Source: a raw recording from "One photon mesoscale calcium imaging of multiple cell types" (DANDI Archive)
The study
The collection images the dorsal cortex of mice with GCaMP6 in one neuron class: excitatory neurons (awake or anaesthetised), or PV, SOM or VIP inhibitory interneurons (awake), so that cortex-wide activity can be compared across brain states and cell types.

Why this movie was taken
It is one recording of many, not chosen for its content, and may be uneventful. Awake mouse PV04 has GCaMP6 in parvalbumin (PV) interneurons; no stimulus or behaviour is recorded. Both hemispheres are seen from above, front at the top (possibly mirrored). Left: raw fluorescence at 470 nm excitation, vessels dark. Right: 470 nm dF/F minus 395 nm (largely calcium-insensitive) dF/F, each against the pixel's median in this clip; brighter means more calcium, black -4.7%, white +4.7%. Light is pooled; single cells are not resolved. Imaged at 10 Hz per wavelength, 3 raw frames averaged per movie frame (0.3 s); 200 frames, 0 to 59.7 s, an excerpt of a longer run. Lightly smoothed and shrunk; no motion or bleaching correction. Vessel-shaped changes and flicker outside the brain are residual blood or movement signals. Scale not reliably recorded.

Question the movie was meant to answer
How does pooled PV interneuron calcium vary over time and across the dorsal cortex of an awake mouse?

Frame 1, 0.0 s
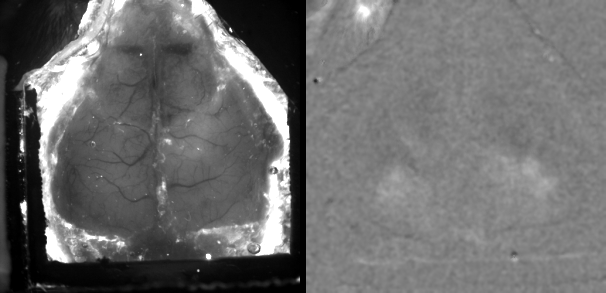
PV interneurons are seen here across both hemispheres of the dorsal cortex, from frontal and motor areas at the front, through somatosensory cortex, to visual and retrosplenial areas behind. In cortex generally, these are mostly fast-spiking basket cells that receive strong excitation from thalamus and nearby pyramidal cells and inhibit the somata of those same neighbours within milliseconds, so their activity tends to rise and fall with local excitation and restrain it. Spiking opens voltage-gated calcium channels, and GCaMP6 brightens as it binds the calcium. Each patch of signal pools many somata, dendrites and axons, and follows firing with a lag. With no task or stimulus recorded, the movie asks how this inhibitory population fluctuates spontaneously with the animal's internal state and behaviour.

At the start, PV calcium is about 1% above its median in two roughly mirror-image patches behind and lateral to the limb areas, probably trunk, parietal or anterior visual cortex, while more anterior cortex is near baseline or slightly below. The pairing suggests shared drive to both hemispheres, through callosal connections or common thalamic and neuromodulatory input, though a residual blood signal could contribute to a change this small. The bright flare at the front comes from fur beside the exposed skull, outside cortex, and is a hint that the animal is moving.

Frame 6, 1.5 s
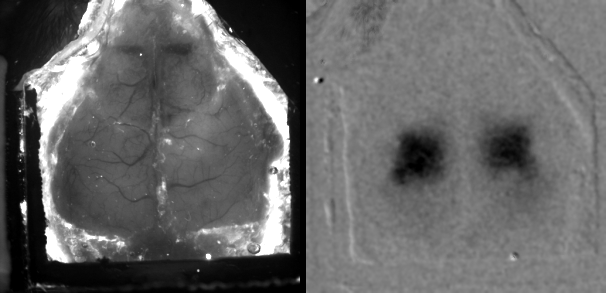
PV interneuron calcium falls steeply in two mirror-image patches, probably limb and trunk somatosensory cortex. The drop starts faintly at about 0.3 s and deepens in place to 3 to 4% below the median at 1.5 s. Meanwhile the raised calcium just behind fades by about 0.6 s and then dips too, whereas most of cortex changes by less than 1%, so this is not a brain-wide state shift. The symmetry suggests that both body maps lost a shared drive. If PV firing stopped, residual calcium clearance and slow GCaMP unbinding would give a decline lasting about a second.

The fur beside the window, displaced at the start, settles into one position by 0.6 s and holds it while the patches fall, so the animal probably stopped moving and limb-related excitation ended. In other work, spiking in limb somatosensory cortex stays raised during locomotion (PMC7556878). Blood explains little of the drop: fluorescence at 470 nm alone falls nearly as far, while the 395 nm reference, taken as the difference between the two signals, stays level or brightens slightly. Extra haemoglobin would have dimmed both.

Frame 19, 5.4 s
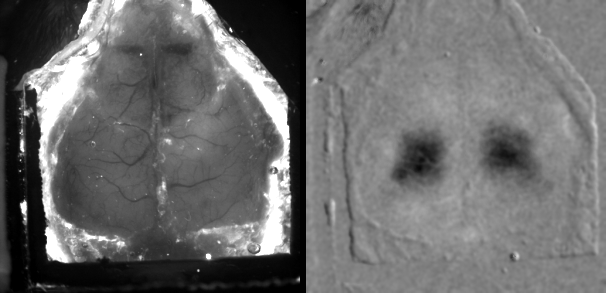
PV interneurons in the paired, probably limb and trunk, somatosensory patches stay low for more than three seconds and then begin to recover. After slight lightening at 2.1 to 2.4 s, stronger in one hemisphere, both patches deepen in place to the display floor by about 4.2 to 4.8 s, then brighten together by 5.4 s, though still more than 2% below the median. GCaMP unbinding alone cannot hold a dip this long, so excitatory drive probably stayed low. The fur beside the window keeps one position through most of the trough and begins to shift around 5.1 s, which suggests that low calcium here means quiet rest.

The recovery comes with a rise of up to about 1% in surrounding cortex, including probable motor areas, which reach half their rise roughly 0.4 s before the patches do. Arousal or motor commands may re-engage PV cells broadly. However, the 395 nm reference brightens then too, and in other work locomotion onset raises even calcium-insensitive GFP by about 1% (PMC12119086), so part of this broad rise may be vascular. Blood does not explain the trough itself, because the reference is above its median throughout, meaning less absorption.

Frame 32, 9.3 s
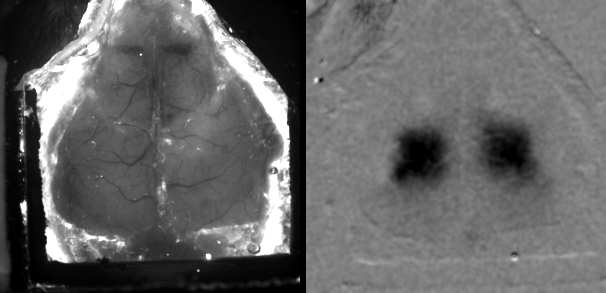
PV interneurons in the paired, probably limb and trunk, somatosensory patches regain their calcium within about a second, then lose it again. They pass the median by 6.0 s, alongside a modest rise in posterior, probably visual, cortex, peak about 1% above it at 6.3 s and stay near or above it until 7.5 s. By 8.1 s both are dimming, one hemisphere ahead of the other, and by 9.3 s both are about at the display floor, with similar outlines to before. The fur beside the window shifts while the patches are up and returns to its resting position at 7.8 s, so a brief movement probably supplied the drive and its end removed it. The decline then fits falling firing plus calcium clearance and GCaMP unbinding.

As the limb patches fall, anterolateral cortex of the later-dimming hemisphere, probably a face area, brightens by 7.8 s, peaks at 8.1 s at over 3% locally and is almost gone by 8.7 s, with no mirrored partner. It is equally strong in the 470 nm fluorescence alone, and the window edges are nearly still when it appears, so calcium fits better than blood or displacement. Input from whiskers or mouth probably excites these local PV cells.

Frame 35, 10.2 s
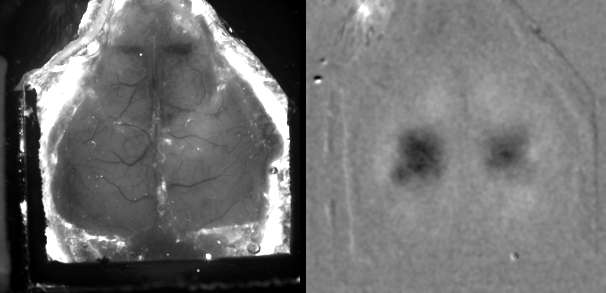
PV interneurons in the paired, probably limb and trunk, somatosensory patches regain calcium abruptly, and this time the rise extends well beyond them. The patches stay near the display floor to 9.6 s, lighten slightly by 9.9 s, then recover sharply by 10.2 s, though still below the median and further in one hemisphere. Roughly mirrored areas in front, probably motor cortex, brighten about 1% above the median, as does posterior, probably visual, cortex; these reach half their rise 0.2 to 0.4 s before the patches do.

The fur beside the window begins to shift by 9.9 s and flares and blurs at 10.2 s, so the animal is probably moving. A likely sequence is that motor commands, limb feedback and arousal-linked acetylcholine or noradrenaline raise excitatory drive to PV cells across these areas, letting inhibition keep pace with excitation. In mouse visual cortex, PV cells are strongly driven by locomotion even in darkness (PMC5030095), so a posterior rise need not be visual. The 395 nm reference also brightens across cortex at this moment, so some of the broad 1% rise may be vascular; the larger patch recovery is not. The unequal recovery suggests that each hemisphere also receives its own input, perhaps from unequal limb use.

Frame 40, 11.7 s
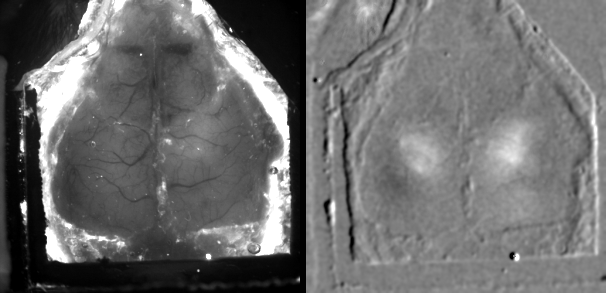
PV interneurons in the paired, probably limb and trunk, somatosensory patches swing from deep trough to strong activation, as if the circuit that lost excitation is now driven hard. Both hemispheres rise together, reaching half of their own climb within about 0.05 s of each other, but not equally: one patch peaks near 3% above the median at 10.8 s, while its partner, still slightly low in its lateral part at 10.5 s, reaches only about half that at 11.1 s. That fits shared timing from a common drive with unequal strength, perhaps from unequal limb use, rather than a relay from one hemisphere to the other.

The steepest rise comes while the window edges are nearly still, so displacement cannot explain it, and it is too fast for blood alone. The fur beside the window stays shifted from its resting position, suggesting continued movement, and limb-related input could sustain PV firing, although GCaMP's slow decay also prolongs the signal.

The weaker frontal and posterior rises fade, leaving activity focused in the patches. Cortex behind and lateral to the weaker patch dips by about 1% at 11.7 s, perhaps from reduced drive or from blood, since the 395 nm reference is dimming by then.

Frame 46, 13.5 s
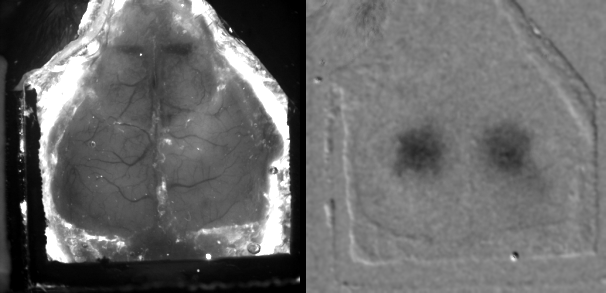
PV interneurons in the paired, probably limb and trunk, somatosensory patches lose their strong activation and drop straight into another trough. Both patches are bright at 12.0 s, weaken by 12.6 s, reach roughly the median by 12.9 s and are clearly below it by 13.2 s, deepening to 13.5 s. The fall is nearly synchronous, one hemisphere slightly ahead, which suggests a shared withdrawal of excitation. Most surrounding cortex stays near its median, and the dip beside one patch has faded.

Edge flicker is weak at 12.9 to 13.2 s, when the patches cross into the trough, so displacement explains it poorly. The fur beside the window, shifted throughout the burst, moves at 12.6 s and is back in its resting position by 13.5 s, so the animal probably settled and limb-related input stopped, leaving residual calcium and GCaMP to decay. That would make the trough the resting level, with the median simply lying between two states.

Delayed blood fits the timing badly. The 395 nm reference is dimmest at about 12.0 s, little more than a second after the calcium peak and while the patches are still bright, and it recovers as the trough forms.

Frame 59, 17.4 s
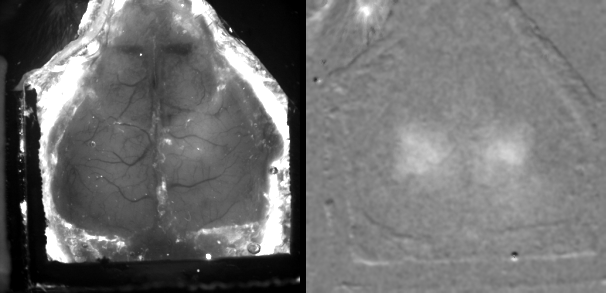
PV interneurons in the paired, probably limb and trunk, somatosensory patches complete another trough-to-activation cycle, suggesting a bilateral circuit that repeatedly loses and regains drive. Both patches deepen to about the display floor by 14.7 s and stay there to 15.9 s; both then climb steeply between 16.2 and 16.8 s, one hemisphere slightly ahead, and are clearly above median by 17.4 s. Cortex behind the leading patch, probably visual or parietal, brightens by about 0.5% between 16.2 and 16.8 s, just before the patches pass their median, perhaps through arousal or locomotor input.

The fur beside the window holds its resting position through the trough and shifts from 16.2 s, together with the climb, so movement probably re-engages limb-related input and PV firing. Small shifts of the window edges are a poorer guide, since strong ones at 14.4 and 15.6 s leave both patches low. Low points have recurred roughly every 5 s, which could reflect intermittent movement or slow vessel oscillation; the rapid rebounds, and a 395 nm reference that is bright rather than dim in the trough, favour calcium.

The deepest troughs spread obliquely backward and outward, and activation returns to much the same ground, as expected if one set of PV cells alternates between rest and drive.

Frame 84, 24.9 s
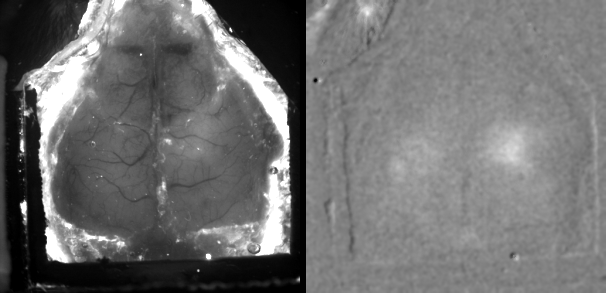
PV interneurons in the paired, probably limb and trunk, somatosensory patches now stay active for more than five seconds, so this bilateral circuit can hold its drive rather than only cycle. Both patches are above median throughout 17.4 to 22.8 s, strongest between about 20.1 and 21.6 s. GCaMP decay alone cannot sustain this, so excitation and PV firing probably continued. The fur beside the window is shifted from its resting position nearly throughout, and it flares and moves most at 19.8 to 20.4 s, suggesting prolonged movement. The window edges are nearly still at 19.8 s, so displacement does not create the patches.

The active territory shifts, spreading obliquely backward and outward at 21.0 s, then shrinking by 23.7 s to small, mirror-image posterolateral foci, as if different body-map parts were driven in turn. At 24.0 to 24.3 s, while the patches are near their median and the fur is briefly back at rest, a faint one-sided anterolateral band appears in the same place as near 8 s, probably another face-area input. By 24.9 s one limb patch rebounds strongly and the other weakly, probably from unequal limb input.

So long a bout breaks the roughly 5 s spacing of the earlier troughs, which weakens slow vessel oscillation and favours irregular behaviour.

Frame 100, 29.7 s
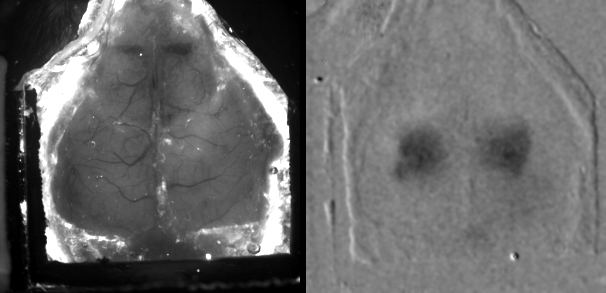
PV interneurons in the paired, probably limb and trunk, somatosensory patches return to strong bilateral activation, then lose it abruptly. The weaker hemisphere catches up by 25.5 s, and both stay high through 28.2 s with a peak near 27.9 s, longer than GCaMP decay alone explains, so excitation probably continued. The edges are nearly still at 26.4 and 27.3 s, so displacement cannot create this plateau.

Active PV cells first form mirrored bands running forward and outward, with a dip behind and lateral to each that deepens by 27.3 s. By 28.2 s the bands are broader and the dips weaker. Neighbouring body-map areas may be suppressed by lateral inhibition or reduced thalamic drive, though spreading blood could also dim them.

Calcium then falls to weakly positive by 28.8 s and into a trough by 29.7 s. The fur beside the window, shifted through the plateau and flaring at 27.3 to 28.2 s, moves back to its resting position between 29.1 and 29.7 s, supporting the idea that movement drives these cells and the trough is near rest. The 395 nm reference dims by almost 1% around 29.1 s, as expected of blood arriving after the burst, but it is already recovering as the trough forms, so blood can account for little of the fall.

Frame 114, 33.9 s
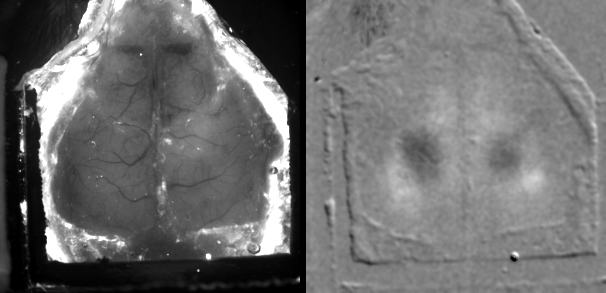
PV interneurons in the paired, probably limb and trunk, somatosensory patches stay low for about four seconds, then regain calcium as activity rises across a wider network. Both patches darken to around the display floor by 31.2 to 31.8 s and lighten only slightly by 33.3 s, while most surrounding cortex stays near its median. The fur beside the window is as still as at any time in the movie so far, in its resting position, so this fits a quiet state with little limb-related excitation. Delayed blood does not explain the depth: the 395 nm reference recovers from the preceding burst by about 31 s and is more than 1% above its median at 33.0 s, while the patches remain low.

Between 33.3 and 33.9 s the patches recover most of the way, one hemisphere further, though their centres are still below the median. PV calcium also rises about 1% above median in paired anteromedial areas, probably motor cortex, and in posterolateral foci, perhaps trunk, parietal or visual cortex. The pattern resembles 10.2 s, suggesting a recurring onset in which motor commands and arousal recruit PV cells while the patches are still climbing. The fur starts to shift at 33.3 to 33.9 s, supporting movement, but the reference is bright too, so some of the broad rise may be vascular.

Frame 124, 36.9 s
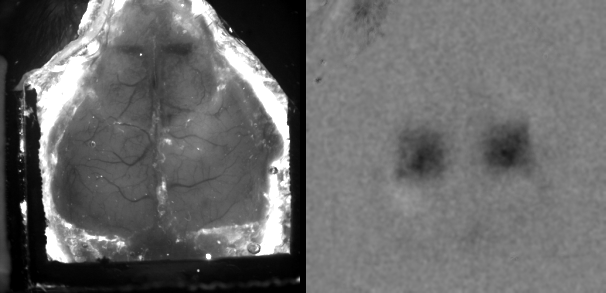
PV interneurons in the paired, probably limb and trunk, somatosensory patches complete the recovery begun at 33.9 s, but this bout lasts only about two seconds before drive is lost again. Both patches pass the median by 34.5 s, merging with their posterolateral surrounds, while the earlier anteromedial, probably motor, rise fades. That order repeats the 10 to 11 s episode and fits movement onset followed by limb feedback.

One hemisphere still holds a strong focus at 35.4 s as its partner weakens, perhaps from unequal limb input. By 36.0 s both patch centres are slightly below median, and by 36.9 s they are nearly 3% below and still falling. Posterolateral foci, active before the patches, also outlast them faintly to 36.3 s, suggesting that those PV cells receive partly separate excitation.

The fur beside the window is shifted through the bout and returns to its resting position at 36.6 s, which supports withdrawal of movement-related drive. The fall begins while the fur is still shifted, however, so drive to the limb areas may wane before all movement stops. The 395 nm reference is dimmest near 36 s and then brightens while the patches keep falling, so blood is not what carries them down.

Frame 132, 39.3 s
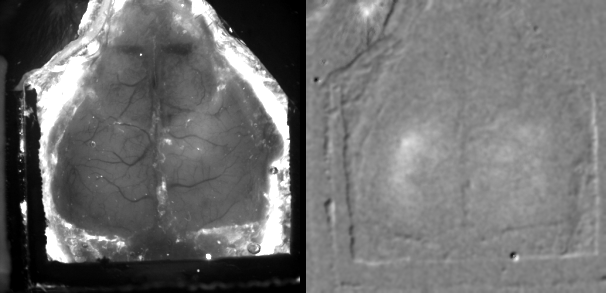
PV interneurons in the paired, probably limb and trunk, somatosensory patches reach another deep low, then regain calcium within about a second as a wider network switches on. Both patches darken in place to about the display floor by 37.8 to 38.1 s and lighten slightly at 38.4 s, while paired anteromedial, probably motor, cortex rises faintly, reaching almost 1% above median at 38.7 s. By 39.0 s the patch centres are only slightly below median, ringed by broad anterior and posterolateral activity. By 39.3 s one hemisphere has a strong band along the lateral side of its patch, and its partner is more weakly raised.

The window edges are nearly still at 38.1 to 38.4 s, so the first motor-area rise is not displacement; motor commands or arousal probably recruit PV cells before limb feedback follows, unequally between sides. Posterior cortex rises about as early as motor cortex, which favours a general arousal signal at least as much as a motor command.

The fur beside the window holds its resting position through the trough and shifts at 38.7 s, brightening as the patches climb, so this low again looks like a pause in movement and the recovery like its return.

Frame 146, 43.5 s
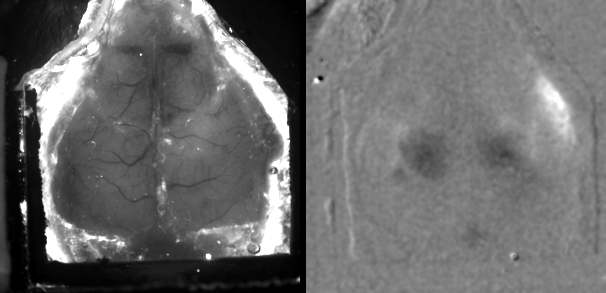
PV interneurons hold another bilateral activation in the probable limb and trunk somatosensory patches, then lose it as activity appears far laterally in one hemisphere. The leading hemisphere stays active from 39.3 to 42.3 s, and its partner strengthens by 40.8 to 41.4 s. At 39.9 s the edges are almost still, so displacement does not make the signal.

A band along the lagging hemisphere's anterolateral margin appears first at 42.3 to 42.6 s, while the limb patches are still active, and fades at 42.9 s as both patch centres drop below median with foci remaining lateral to them. At 43.2 to 43.5 s it returns much more strongly, to more than 4% locally, and those foci are lost. It lies in the same place as the bands near 8 and 24 s and again has no mirrored partner, so probably one-sided input from the whiskers or mouth excites local PV cells as limb drive falls. The band is just as strong in the 470 nm fluorescence alone and the edges are quiet at 43.2 s, so blood or displacement fits poorly.

This limb trough is shallow, and the fur beside the window keeps moving through it. Low limb-area calcium therefore need not mean a still animal: face areas can be driven while limb areas are not.

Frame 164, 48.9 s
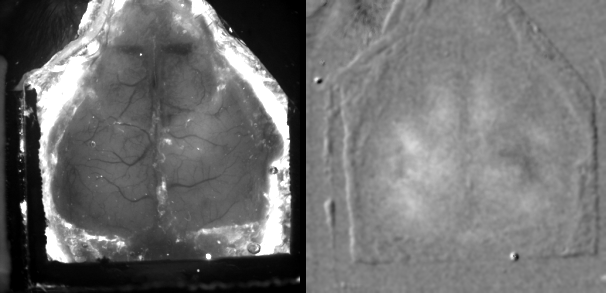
PV interneurons in the paired, probably limb and trunk, somatosensory patches respond to a brief return of drive, lose it within about two seconds, then join a wider, lopsided activation. Both patches and their posterolateral surrounds are above median at 44.4 s with the edges nearly still, slightly low by 45.3 s, and about 3.5% below at their centres by 46.8 to 47.1 s.

The one-sided anterolateral band fades by 44.4 s but returns in the same place at 45.6 s and peaks at 45.9 s, at about two thirds of its earlier strength, as the limb patches fall again. The window edges are nearly still at 45.6 to 45.9 s, so displacement does not explain it. Repeated whisker or mouth input to local PV cells remains the likeliest reading. The fur beside the window is moving and off its resting position at 45.9 to 47.1 s, so this too is a limb-area low in an animal that is not still.

By 48.0 s small foci rise around the still-low patches, and by 48.9 s paired anteromedial, probably motor, areas and much of one hemisphere are active. The hemisphere that lagged near 39 s lags again, probably from weaker limb input. The fur does not brighten now, but it stays displaced, so movement probably accompanies this onset as well.

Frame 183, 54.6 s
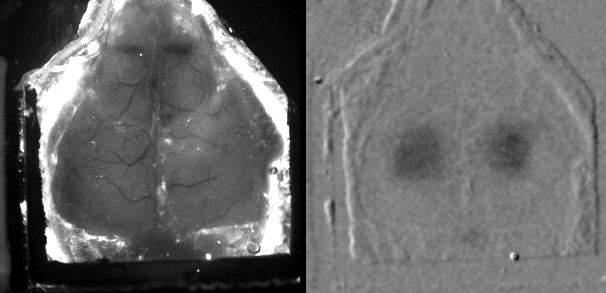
PV interneurons in the paired, probably limb and trunk, somatosensory patches complete their recruitment strongly, hold activity for about four seconds, then lose it abruptly. By 49.8 s the lagging hemisphere has caught up, and both patches reach the display ceiling by 50.1 s, with weaker anteromedial, probably motor, activity that fades by 51.0 s. The edges are almost still at 49.8 s, so displacement does not create this peak. Again the wider network comes first and limb-area PV cells follow, consistent with motor commands or arousal preceding limb feedback.

Activity wanes by 51.6 s, shifts into mirrored posterolateral bands at 52.8 s and breaks into weaker foci at 53.7 s, perhaps as different body-map parts are driven. Both patches then plunge well below median by 54.6 s. The 395 nm reference is dimmest at 51.6 s, by about 1.2%, when the patches are still strongly positive, and has largely recovered before the plunge, so withdrawal of excitation fits better than blood.

The fur beside the window is shifted throughout the bout, brightest at 51.6 to 53.4 s, after the calcium peak, and moves back toward its resting position at 54.6 s. Different movements may accompany the onset and maintenance, and the drop coincides with the animal settling.

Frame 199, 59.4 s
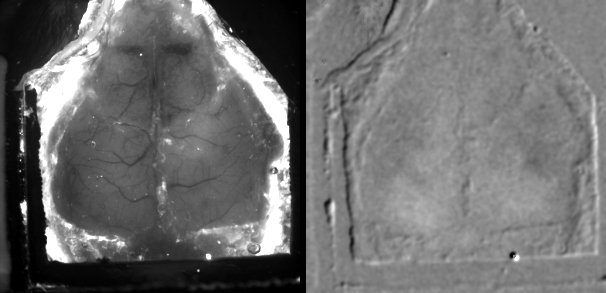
PV interneurons in the paired, probably limb and trunk, somatosensory patches pass through one more deep trough, then regain about 4% of their signal in under a second. Both patches keep falling after 54.6 s, one hemisphere slightly ahead at 55.5 s while the edges are nearly still. They sit at or near the display floor from 57.0 to 58.2 s, lighten only slightly by 58.5 s, and reach about the median by 59.4 s. Posterior, probably visual, cortex is then slightly raised. The fur beside the window shifts briefly at 55.2 s, lies still in its resting position from about 56.4 to 58.2 s, and moves again from 58.5 s. Returning limb-related excitation and arousal probably make these cells fire again.

A faint midline spot at the back of the window, perhaps over a venous sinus, dims with the trough, so some blood signal remains uncorrected there. It dims by less than 1%, though, and the 395 nm reference in the patches is above its median, so the trough is mainly calcium.

Across the minute, PV calcium varies mainly as irregular bilateral swings in these patches. The wider network often rises slightly before them, and side differences are mostly of strength rather than timing, consistent with shared drive plus local input.

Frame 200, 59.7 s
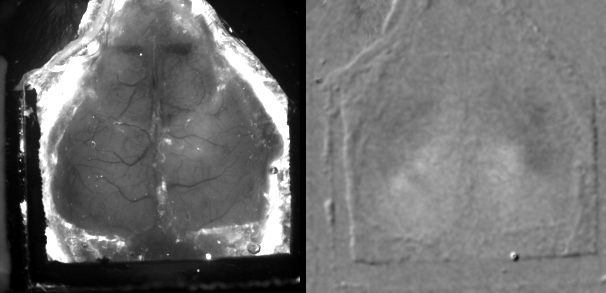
PV interneurons in the paired, probably limb and trunk, somatosensory patches continue their recovery from the last trough, so the movie ends as another bout seems to begin. The gain since 59.4 s is small, a few tenths of a percent, but it brings a mirrored pair of patches beside the midline to about 1% above the median. In one hemisphere this forms an oblique band reaching backward and outward, with small foci in ground that was still slightly low. The posterior, probably visual, rise persists. Edge shifts reverse sign and weaken while the cortical signal holds, so displacement explains it poorly; returning limb-related excitation probably drives PV firing.

Cortex lateral to the other hemisphere's patch stays low, with a sharper border, and anterolateral cortex is slightly low on both sides. Some of this was already present at 59.4 s, so it could be incomplete recovery, uncorrected blood or lateral suppression. Recruitment is therefore selective within the body map and uneven between hemispheres, as in earlier onsets.

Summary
PV interneurons receive thalamic and local pyramidal excitation and inhibit the neighbours that drive them, so their pooled calcium should follow local excitation, smoothed by GCaMP's slow decay. Here the largest changes are bilateral swings in two mirror-image patches, probably limb and trunk somatosensory cortex. Calcium falls from 0.3 s and is low at about 1.5 to 5 s, 9 to 10 s, 13 to 16 s, 30 to 33 s, 37 to 38 s, 43.5 s (shallow), 46 to 47 s and 55 to 58 s. Between troughs the patches regain calcium, often within a second, and are strongly active near 11, 17 to 22, 25 to 28, 35, 39 to 42 and 50 to 53 s, with another bout apparently beginning at 59.7 s. Paired anteromedial, probably motor, and posterior cortex often rise slightly first. Fur beside the window lies still in one position during the deepest troughs and is displaced during active bouts, so movement, limb feedback and arousal probably supply the shared drive, though behaviour itself was not recorded. Blood is not the main cause of the troughs: 470 nm fluorescence alone falls by about 3%, while the 395 nm reference is above its median in them.

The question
The movie answers this partly. Pooled PV calcium varies irregularly over seconds, with troughs and active bouts lasting roughly one to five seconds, and no steady rhythm. Variation is concentrated in the paired patches, from at least 4% below the median (4.5 and 57.9 s) to at least 4% above (50.1 s), while motor and posterior, probably visual, cortex changes by only 1 to 1.5%. The two patches move together (correlation about 0.98), differing mainly in strength at onsets (10.8, 48.9 s), and one hemisphere's lateral area can rise while the patches are falling or low (8.1, 43.5, 45.9 s). In two other PV mice from the collection, the largest changes also fall in paired central patches. Causes remain partly unresolved: fur position is only an indirect sign of movement, areas are inferred from position, the small broad rises may include vascular signal, and display limits hide the true extremes. One minute from one mouse cannot establish what is typical.

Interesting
1. PV cells in probable motor cortex, and in posterior cortex, rise about 0.2 to 0.5 s before the somatosensory patches at several onsets (5.4, 10.2, 16.2, 33.9, 38.7 s). Arousal or motor commands may precede limb feedback. Confidence is moderate for the order and low for the cause, because the 395 nm reference also brightens at most of these onsets and locomotion onset alone can raise calcium-insensitive fluorescence by about 1% (PMC12119086). Limb video, pupil tracking, a GFP control and onset-aligned averages would test it, as would blocking limb afferents.

2. One hemisphere's anterolateral PV cells activate repeatedly without a mirrored partner, near 8.1, 24.0 (faint), 42.3 to 43.5 and 45.9 s, always in the same place and mostly as the limb patches fall. Whisker or mouth input could drive them while limb drive drops. Confidence is fairly high that this is calcium, because it appears equally in the 470 nm fluorescence alone and with the window edges nearly still, and low for the cause. Whisker and face video and single-whisker mapping would help.

3. The troughs recur in nearly the same ground, and most coincide with still fur, so they are probably rest between driven periods. The lows at 43.5 and 46 to 47 s occur while the fur moves, so loss of limb drive or active suppression during face movement is also possible. Confidence is high that they recur and are not mainly blood, moderate that the deep ones are rest. Body video, simultaneous excitatory-cell imaging and PV-cell electrophysiology would separate these.

